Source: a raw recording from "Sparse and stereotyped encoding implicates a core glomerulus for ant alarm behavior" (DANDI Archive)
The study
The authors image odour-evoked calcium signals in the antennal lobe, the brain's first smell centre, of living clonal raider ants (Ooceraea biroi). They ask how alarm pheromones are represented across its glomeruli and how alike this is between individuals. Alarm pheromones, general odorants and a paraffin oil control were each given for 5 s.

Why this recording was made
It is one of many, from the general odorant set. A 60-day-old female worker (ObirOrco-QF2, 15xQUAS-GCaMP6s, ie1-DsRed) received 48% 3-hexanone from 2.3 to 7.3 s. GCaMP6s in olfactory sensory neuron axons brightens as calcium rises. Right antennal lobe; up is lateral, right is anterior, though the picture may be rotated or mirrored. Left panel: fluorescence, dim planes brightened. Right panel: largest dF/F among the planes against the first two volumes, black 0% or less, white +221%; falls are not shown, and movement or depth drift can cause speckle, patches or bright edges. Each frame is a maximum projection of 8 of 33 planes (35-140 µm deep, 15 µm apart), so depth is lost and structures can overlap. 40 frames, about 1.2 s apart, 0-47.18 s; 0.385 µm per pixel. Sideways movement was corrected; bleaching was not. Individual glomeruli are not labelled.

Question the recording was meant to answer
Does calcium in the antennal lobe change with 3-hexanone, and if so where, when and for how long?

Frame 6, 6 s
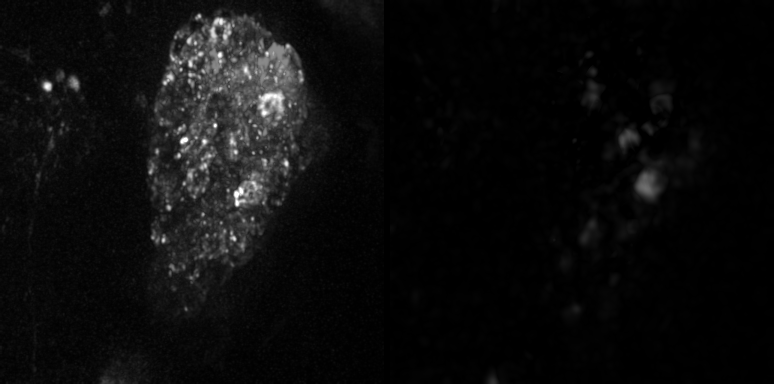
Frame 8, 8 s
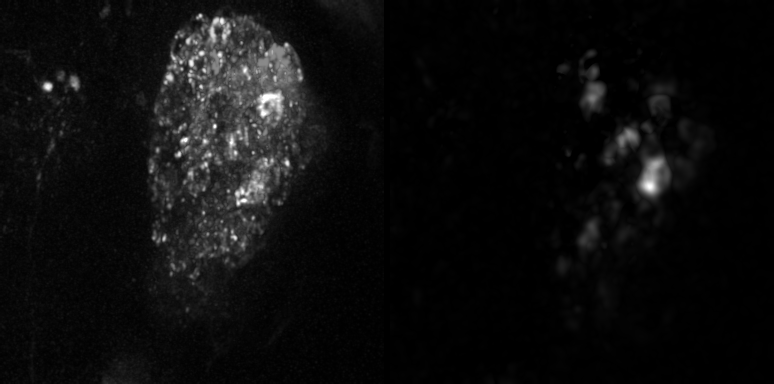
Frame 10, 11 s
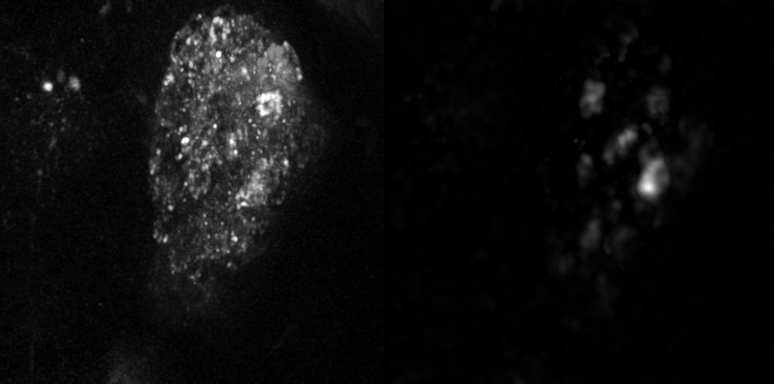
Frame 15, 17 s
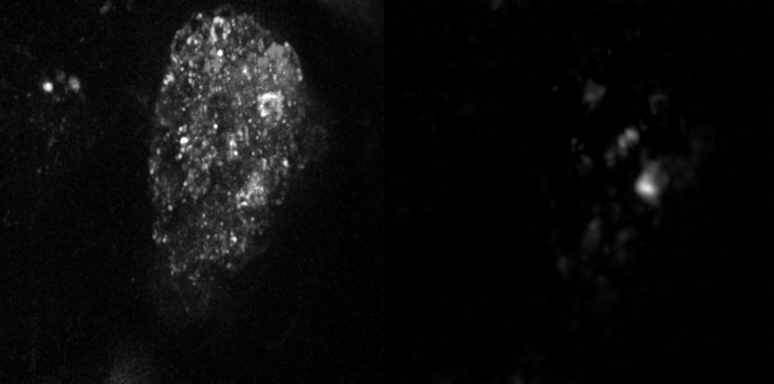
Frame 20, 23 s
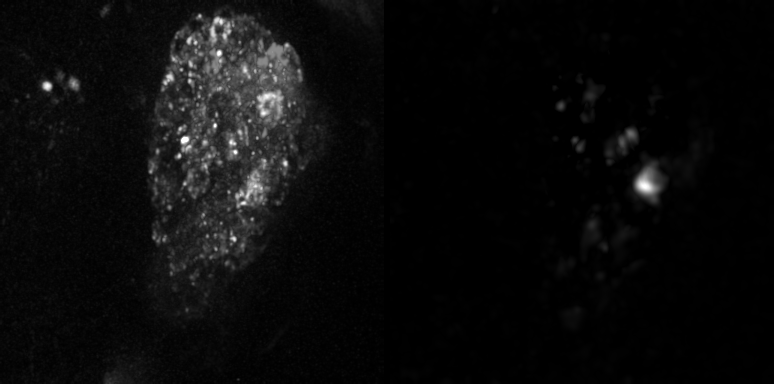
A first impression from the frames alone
Terminals of one glomerulus stay raised about 40 s after a 5 s odour while most responding neighbours recover. Frames: the leading patch rises from 5 s, is near peak by 8-12 s, and is still well above baseline at 47 s. The ring-shaped and lateral patches fade by about 25-30 s. Knowledge: GCaMP6s decay is much shorter than 40 s, and all terminals carry the same indicator, so sensor kinetics do not readily explain the difference. Inference: a very sensitive receptor reading residual 3-hexanone, slow receptor shut-off, or slow calcium extrusion in this axon type. Depth shifts make the late amplitude uncertain, but not the basic persistence, which the notes say recurs in this ant's second recording.

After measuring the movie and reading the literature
One ant smell unit stays on after odour
After a five-second puff of 3-hexanone, one spot in an ant's first smell centre kept a raised calcium signal for about 40 seconds while most neighbouring spots returned towards rest, although the recordings cannot show whether lingering odour or the nerve cells themselves caused this.

Missing tests first: I had projections, not planes, so the patch could not be followed in depth; there was no paraffin oil movie, no odour-detector trace and no dose series. The cause is therefore untested, and movement is unlikely but not excluded.

What is seen: after 5 s of 48% 3-hexanone, a small core in the anterior half of this ant's right antennal lobe kept 0.83 of its early peak at 45 s, while 4 of 5 measured neighbours fell to 0.08 or less and one stayed at 0.42. The same ant's other recording gave 0.77, against 0.08-0.29 for five others. Counting all, a patch of this kind is in 3 of 4 3-hexanone recordings, from 2 of 3 ants; the third ant has none among 9 automatic regions. In this ant the late signal is 3-5 times the largest value elsewhere in the lobe, and it is in raw fluorescence too.

What goes against a simple reading: regions centred on the early response, not on the persistent core, keep only 0.54 and 0.48. The patch is composite, its anterior half recovering. In the main movie the late climb follows a movement event and reaches the display ceiling. Decay in the other recording is uneven. Ethanol gave no sustained rise, but the focal depth may not match. In an alarm pheromone movie from another ant, pixels at these coordinates also rose late; this is undecided.

Could the projection have made it? It takes the largest rise among 8 of 33 planes over a two-volume baseline and hides falls, so it favours any plane that drifts into bright structure. That can make main's late climb and the late puncta. It is less likely to make a filled patch that starts with the odour and stays in two recordings.

All axons carry one indicator, and in rec_16004112 stronger patches recover while weaker ones persist, so sensor saturation alone is unlikely, though this ant's core is its strongest patch. Lingering odour on a sensitive receptor is my favourite (about 50%); slow receptor or calcium shut-off is about 27%. Latency does not decide.

The dataset's paper could not be read. The nearest paper opened, PMC11265976, from the same laboratory, states that the 3-hexanone response of glomerulus PGb declines more slowly in old ants; whether this patch is PGb is unknown. Axon calcium outlasting odour is known in flies. What is left as new is the strong contrast within one lobe, a modest new case of a known kind.

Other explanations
1. Depth movement making all of the persistence: about 12%. For: main drifts and jumps at 35 s, core anticorrelated with alignment, late puncta; in the ethanol movie movement alone gives crescents reaching 150% beside this site. Against: those come and go (disk mean at most 55% beside the site, 16% on it), whereas the core rises with the odour and stays filled in two recordings of this ant. Needs per-plane tracking, not possible on projections. 
2. GCaMP6s kinetics or saturation as sole cause: about 8%. For: the core is the strongest patch in both recordings of this ant. Against: in rec_16004112 patches of 538% and 544% fall to 0.15 and 0.25 while patches of 406% and 213% keep 0.81-0.82; in rec_15994410 290% patches fall to 0.08-0.13. The stronger-patch comparison therefore rests on one recording. 
3. Residual odour with a sensitive receptor: about 50%. Needs an odour-detector trace and a dose series; neither available. 
4. Intrinsic slow receptor shut-off or calcium clearance, or weak presynaptic inhibition in that glomerulus: about 27%. Nothing here tests it. 
5. Spontaneous activity: about 3%; onset follows the odour in the three recordings that show it.

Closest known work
PMC11265976 (opened): nearest. Same line, odour, dose and age; slower decline of the 3-hexanone response of PGb in old ants. Left as new: the contrast, within one lobe, between a patch holding most of its peak to 45 s and recovering neighbours. 
PMC5960692 (opened): Drosophila ORN axon calcium; median 27% 'prolonged' glomerular responses after a near-square, detector-checked pulse; most returned within 20 s. Differs: fly, shorter. 
PMC6581506 (opened, passages): Drosophila; a figure legend notes slow decay outlasting the stimulus in DL1 and DM6 at some concentrations. 
PMC2841603 (opened, passages): Camponotus projection neurons; return over several seconds, some prolonged tonic responses. Differs: second-order neurons, 1 s odours. 
PMC3499765 (opened, passages): Drosophila OSN dynamics depend on receptor type; no comparable tail found in the passages. 
PMC4994068 (search abstract only): sustained peripheral OSN responses to strong pulses, shaped by presynaptic GABA receptors.

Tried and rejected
Bleaching: wrong sign. Drift as the whole cause: judged unlikely, not excluded; kept for main's late climb. Amplitude alone: judged unlikely from rec_16004112 mainly. Early onset as proof of sensitivity: dropped, latencies overlap. Ethanol as a clean negative: downgraded, depth may not match. A 'smooth' decay in rec_15994410: dropped, the trace is uneven. Not possible here: per-plane traces, paraffin oil, odour detector, doses, identity with PGb.

